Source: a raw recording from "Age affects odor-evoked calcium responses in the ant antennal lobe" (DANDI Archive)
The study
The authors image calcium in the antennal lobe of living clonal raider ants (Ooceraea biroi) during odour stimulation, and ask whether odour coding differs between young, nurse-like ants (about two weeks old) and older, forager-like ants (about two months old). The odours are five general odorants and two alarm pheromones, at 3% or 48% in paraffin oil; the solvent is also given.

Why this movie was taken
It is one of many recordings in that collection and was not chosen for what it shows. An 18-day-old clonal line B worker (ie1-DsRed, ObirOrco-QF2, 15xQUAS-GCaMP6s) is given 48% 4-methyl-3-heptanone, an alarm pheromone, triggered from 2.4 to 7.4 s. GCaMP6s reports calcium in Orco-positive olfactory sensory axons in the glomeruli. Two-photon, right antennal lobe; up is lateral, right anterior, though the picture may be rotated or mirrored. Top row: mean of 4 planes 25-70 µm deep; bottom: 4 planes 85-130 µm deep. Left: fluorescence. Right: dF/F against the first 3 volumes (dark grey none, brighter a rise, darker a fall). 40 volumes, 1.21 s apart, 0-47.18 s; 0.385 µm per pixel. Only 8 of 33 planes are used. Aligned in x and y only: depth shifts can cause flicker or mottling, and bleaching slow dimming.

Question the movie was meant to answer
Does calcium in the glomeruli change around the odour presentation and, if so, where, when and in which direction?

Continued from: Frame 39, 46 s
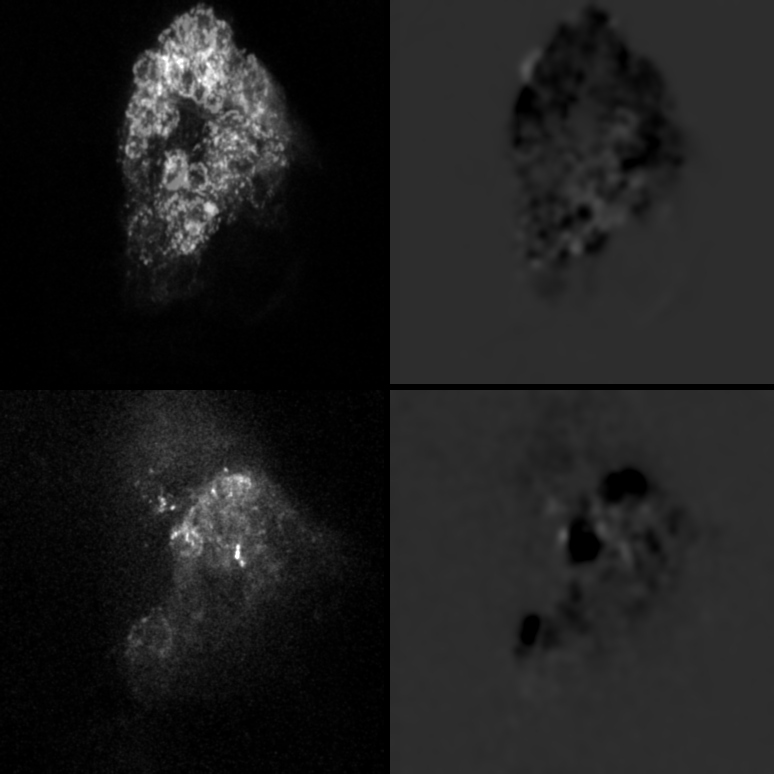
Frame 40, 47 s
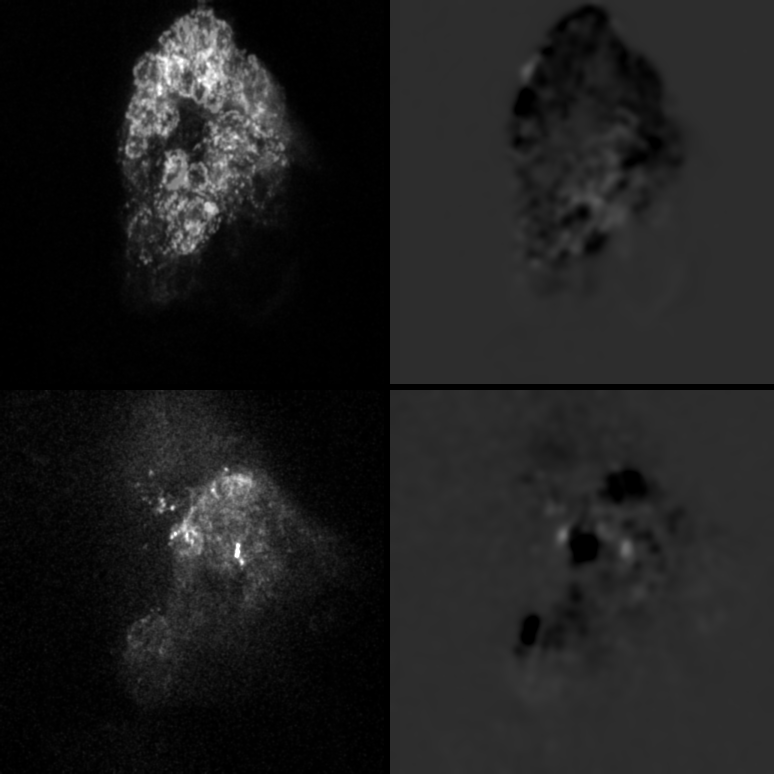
The deep lobe probably makes one more small movement as the recording ends, and no glomerulus starts a new response. The thin streak of rise inside the arch condenses within one volume into a compact spot. It lies over a short, very bright piece of labelled tissue, where a slight displacement would look like a large signal change. The persistent posterior spot brightens again beside its strong fall, and its repeated waxing and waning 40 s after the trigger fits displaced axons better than odour-driven calcium.

In the superficial lobe, the mottled falls soften while a thin fall outlines the lateral margin, which again suggests a moving tissue edge.

The candidate alarm-responsive glomerulus ends at its baseline signal overall, with only a sliver at its outer edge still raised. Because the lobe has dimmed by about 12%, probably through bleaching and drift, a small excess of calcium could remain. A rise during the odour and a slow return over some 30 s make a response to 4-methyl-3-heptanone the likelier reading. Depth correction and solvent trials would still be needed to settle how much of the signal is calcium.

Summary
The antennal lobe receives odour information through sensory axons that gather, by shared receptor, into glomeruli. Odour-evoked spikes let calcium into their terminals, and GCaMP6s reports it. At rest (0 s), the Orco-positive axons formed packed superficial glomeruli, many outlined as rings, and a deeper arch with a separate cluster.

At about 6 s, during the trigger, one glomerulus about 11 µm across at the posterolateral edge (if the stated orientation holds) brightened by about 22%. It reached nearly 40% at 10–13 s, held about 36% to 16 s, fell to 17% by 22 s and about 6% by 40 s, and was back at baseline at 47 s, apart from a strip at its outer edge. Because the lobe dimmed by about 12%, a small excess over its neighbours remained. No widespread activation followed.

The brain probably moved throughout. The medial terminals flickered between rises and falls, and superficial falls deepened by 22 s and again at 28 s, then partly lifted by 34 s. In the deep lobe, a small spot beside a fall peaked at 24 s and later weakened. Falls in the arch and cluster deepened quickly to about 15 s and then more slowly, probably because those axons shifted in depth, although lower resting calcium is possible.

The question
Yes, at one place: a posterolateral superficial glomerulus gained calcium from about 6 s, more than 3 s after the trigger began, and lost it slowly over the next half minute. The 11 s frame shows the rise best against 0 s. Its confinement, timing and slow decline fit a response to 4-methyl-3-heptanone. In a second recording of this ant with the same odour, the same glomerulus rose by about 20% and faded by the end; with 48% ethanol it did not rise. Another young ant given this odour also showed a patch in a similar position, though matching glomeruli between ants is uncertain. Depth displacement still shapes the signal: the dip at 28 s, the strip that persists and the fall beside it are probably movement.

No other glomerulus responded convincingly. The deep spot also appeared, more weakly, in this ant's ethanol recording, so it is not specific to the alarm pheromone. The falls are not good evidence of inhibition, because they are mottled, reverse quickly or accompany changed texture. No solvent trial was compared, and only 8 of 33 planes were seen, so other responding glomeruli may have been missed.

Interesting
First, many superficial glomeruli appear as rings at 0 s. Sensory terminals may occupy a glomerulus's outer shell, leaving its centre to projection and local neurons; in hornets, sensory axons form claw-like endings in the outer rim, or cortex (PMC5469875). I am moderately sure of the rings but less sure of the wiring. Yet the responding glomerulus brightened more in its interior than along its rim, which suggests finer terminals inside, out-of-focus light or a shifted slice. Co-labelling sensory axons, projection neurons and synapses would test it.

Second, the responding glomerulus far outlasts the trigger, holding near its peak until about 8 s after it ended and then taking some 30 s to fade. GCaMP6s kinetics alone should not take this long, so lingering vapour or prolonged receptor firing could keep an alarm signal available. The same slow decline in the repeat makes me moderately confident that the outlasting is real, but not of its cause. Antennal recordings, vapour measurements and depth-corrected repeats with solvent would separate these.

Third, three deep sites (the arch's lateral top, its posterior glomerulus and the separate cluster) show falls that never lift, by about 26%, 36% and 54% at the end. Superficial falls partly reverse. Their terminals may have started with high spontaneous calcium that declined, but the cluster's changing outline and similar falls in the repeat make drift or local bleaching likelier. All 33 planes, a co-expressed calcium-insensitive marker in the same axons and odour-free recordings would test this.

